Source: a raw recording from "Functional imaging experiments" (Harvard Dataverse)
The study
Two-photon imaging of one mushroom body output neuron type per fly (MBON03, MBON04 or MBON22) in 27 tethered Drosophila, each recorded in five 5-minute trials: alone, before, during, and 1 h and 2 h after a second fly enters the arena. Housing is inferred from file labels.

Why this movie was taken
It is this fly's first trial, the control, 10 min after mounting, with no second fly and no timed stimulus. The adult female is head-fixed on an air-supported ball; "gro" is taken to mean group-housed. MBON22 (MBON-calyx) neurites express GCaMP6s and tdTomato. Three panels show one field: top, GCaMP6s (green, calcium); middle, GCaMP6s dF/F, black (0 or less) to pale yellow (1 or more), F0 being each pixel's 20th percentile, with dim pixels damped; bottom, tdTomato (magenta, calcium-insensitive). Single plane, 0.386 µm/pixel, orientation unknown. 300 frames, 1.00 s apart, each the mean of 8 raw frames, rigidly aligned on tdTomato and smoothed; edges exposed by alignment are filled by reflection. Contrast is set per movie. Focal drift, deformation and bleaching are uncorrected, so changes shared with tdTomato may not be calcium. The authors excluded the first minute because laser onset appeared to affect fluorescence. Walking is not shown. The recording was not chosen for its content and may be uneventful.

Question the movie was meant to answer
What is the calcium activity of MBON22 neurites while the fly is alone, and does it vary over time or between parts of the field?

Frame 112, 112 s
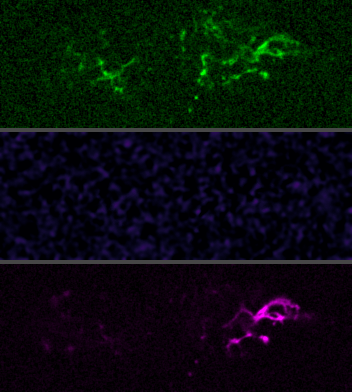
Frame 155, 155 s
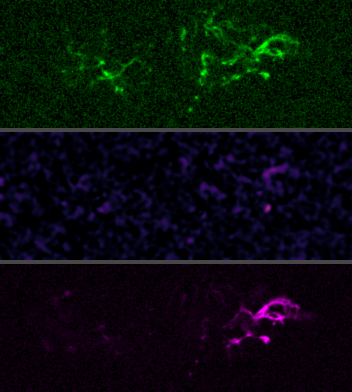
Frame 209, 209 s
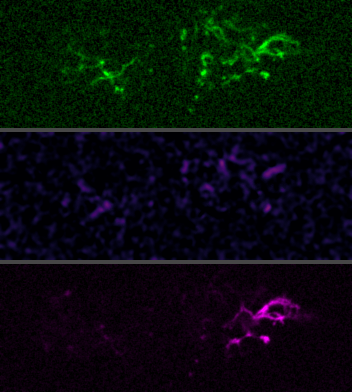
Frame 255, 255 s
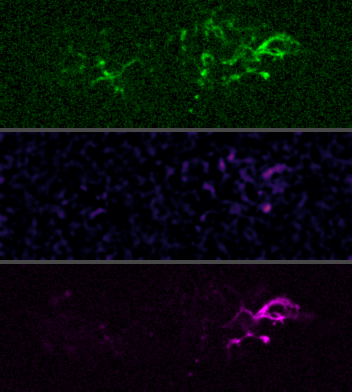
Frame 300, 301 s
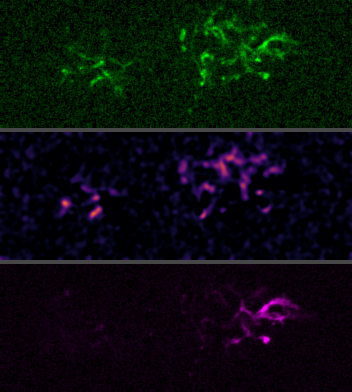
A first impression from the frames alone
A sustained, arbor-wide calcium rise with no timed stimulus, recruiting neurite groups in sequence. Seen: the loop and lower branch brighten near 260 s. From about 271 s every visible neurite brightens together, with diffuse dF/F along whole processes at 274 s and a broad haze around the loop's base in the kymograph that differs from its earlier sharp pulses. My notes measured about 30% in the loop and lower branch and 10-20% elsewhere at matched depth, with tdTomato steady. Established: GCaMP6s brightening without tdTomato change is what calcium predicts. Inference: shared spiking or sustained drive in a fly that is alone, possibly a change of internal or behavioural state. The change of depth from about 282 s confounds the later part, so 271-281 s is the strongest evidence.

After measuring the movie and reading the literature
Calcium rise spans two separate neurite groups
In one resting fly, branches that look like a single neuron's tree behave as two interleaved groups with mostly separate calcium changes, and the late overall brightening is one moment when both groups rose; which cells they are, and what drove them, is untested.

What drove the event, and which cells carry it, could not be tested: there is no walking trace, no cell-body tracing, and only one fly. MBON22 (MBON-calyx) has one cell per hemisphere, with terminals in the crepine of both sides (PMC4273437). The first reader saw its whole visible arbor brighten late in a trial with no second fly, and proposed recruitment in sequence.

The brightening is real, as one event. Against frames of matching tdTomato shape, GCaMP at frames 270-281 is up about 30% in the loop and lower branch, 19% in the tuft, 14% on the left and 9% in the varicosities, with tdTomato flat or lower. Matching on GCaMP's own pattern agrees. Loop and lower branch reached 16-19% at frames 60-90, so their rise is large but not unlike anything earlier. After frame 281 matching is poor.

The sequence is only half right. Near frame 259 the loop and lower branch rise alone. In the main event the other parts step up on both sides at 270-272 and peak at once, while the loop peaks last, at 278.

The likely reason is that this is not one arbor. tdTomato/GCaMP is bimodal, and the early rise follows it (r=0.79). Clustering GCaMP time courses with the event left out recovers the two classes (AUC 0.996 here, 0.931-0.982 in the fly's four other trials). At equal distances, same-class pixels correlate more in 5 of 5 trials. The poor class moves together across the midline in 5 of 5 (r=0.69-0.95), the rich class strongly in only 3 of 5.

Several results count against this. Without depth correction the classes disappear (AUC 0.57-0.64). tdTomato itself gives 0.80 in this movie, so part of its class structure is optical, though the other trials give 0.51-0.69. After-2h is not robust (0.609). In after-1h the classes are moderately correlated.

Processing could contribute: a single plane, 8-frame averaging, smoothing and alignment on tdTomato, which the loop dominates, can turn tilt or depth change into apparent group differences. They do not readily explain GCaMP rising while tdTomato does not.

The simplest identity for the classes is the left and right MBON22, differently labelled, but an off-target cell or separate compartments remain possible. A weaker joint rise occurs in 1 of 4 other trials. Walking, which raises activity brain-wide (PMC10168698), is a candidate trigger. Larval output neurons are known to differ in laterality (PMC12889419). The record reports none of this, and the source paper was not found. Tracing each class in the raw stack, and aligning both to the treadmill in other flies, would decide it.

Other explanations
1. Off-target cell type supplies one class, about 0.25. For: about 6-fold reporter ratio difference. Against: not needed, as MBON22 is a bilateral pair. Driver unknown; not excluded.
2. Compartments of one cell or pair (dendrite v axon, or different reporter trafficking), about 0.15. Against: classes are interleaved on the right and recur across the midline. Not excluded.
3. Drift or deformation causes the rise, about 0.1. For: excursions about every 8 s, tdTomato declining, tdTomato residuals carry class structure in this movie (AUC 0.80). Against: tdTomato flat or lower at good match, two matching methods agree.
4. Laser onset, bleaching or gain: below 0.03; background flat at 270-281.
5. Sequential recruitment along one arbor, about 0.1: the loop led the small 259 rise, but peaked last in the main event.

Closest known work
NEAREST: PMC4273437 (opened): MBON-calyx (MB-CP1), one per hemisphere, bilateral crepine terminals. Same cell type and fits the geometry; no ongoing activity. What is left as new is only the mostly separate ongoing calcium of two reporter-distinct groups in one fly.
PMC12889419 (opened, passages): larval MBON odour responses range from lateralized to symmetric. Same theme; differs in larva, odour stimulus and cell types.
PMC10168698 (opened, passages): walking raises activity brain-wide; possible trigger, no MBON22 in passages read.
PMC7909955 (opened, passages): connectome listing of MBON22; no physiology in passages read.
PMC7582864 (search opening only): mushroom body gamma lobe in social attraction; different cells.

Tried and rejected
Raw ROI traces mix in depth excursions. Clustering GCaMP without depth correction fails (AUC 0.57-0.64) and tdTomato clustering as negative control is clean in 4 of 5 movies at most, reaching 0.80 in the main one. After-2h gives no robust classes with depth taken from tdTomato-poor pixels (0.609). Lag analysis gave no consistent lead. After-1h steps at frame 247-248 coincide with motion and tdTomato jumps, so are not counted. Laser onset and gain rejected from background. Behaviour alignment impossible: calcium and behaviour movies are not frame-matched. First script failed on a missing module.

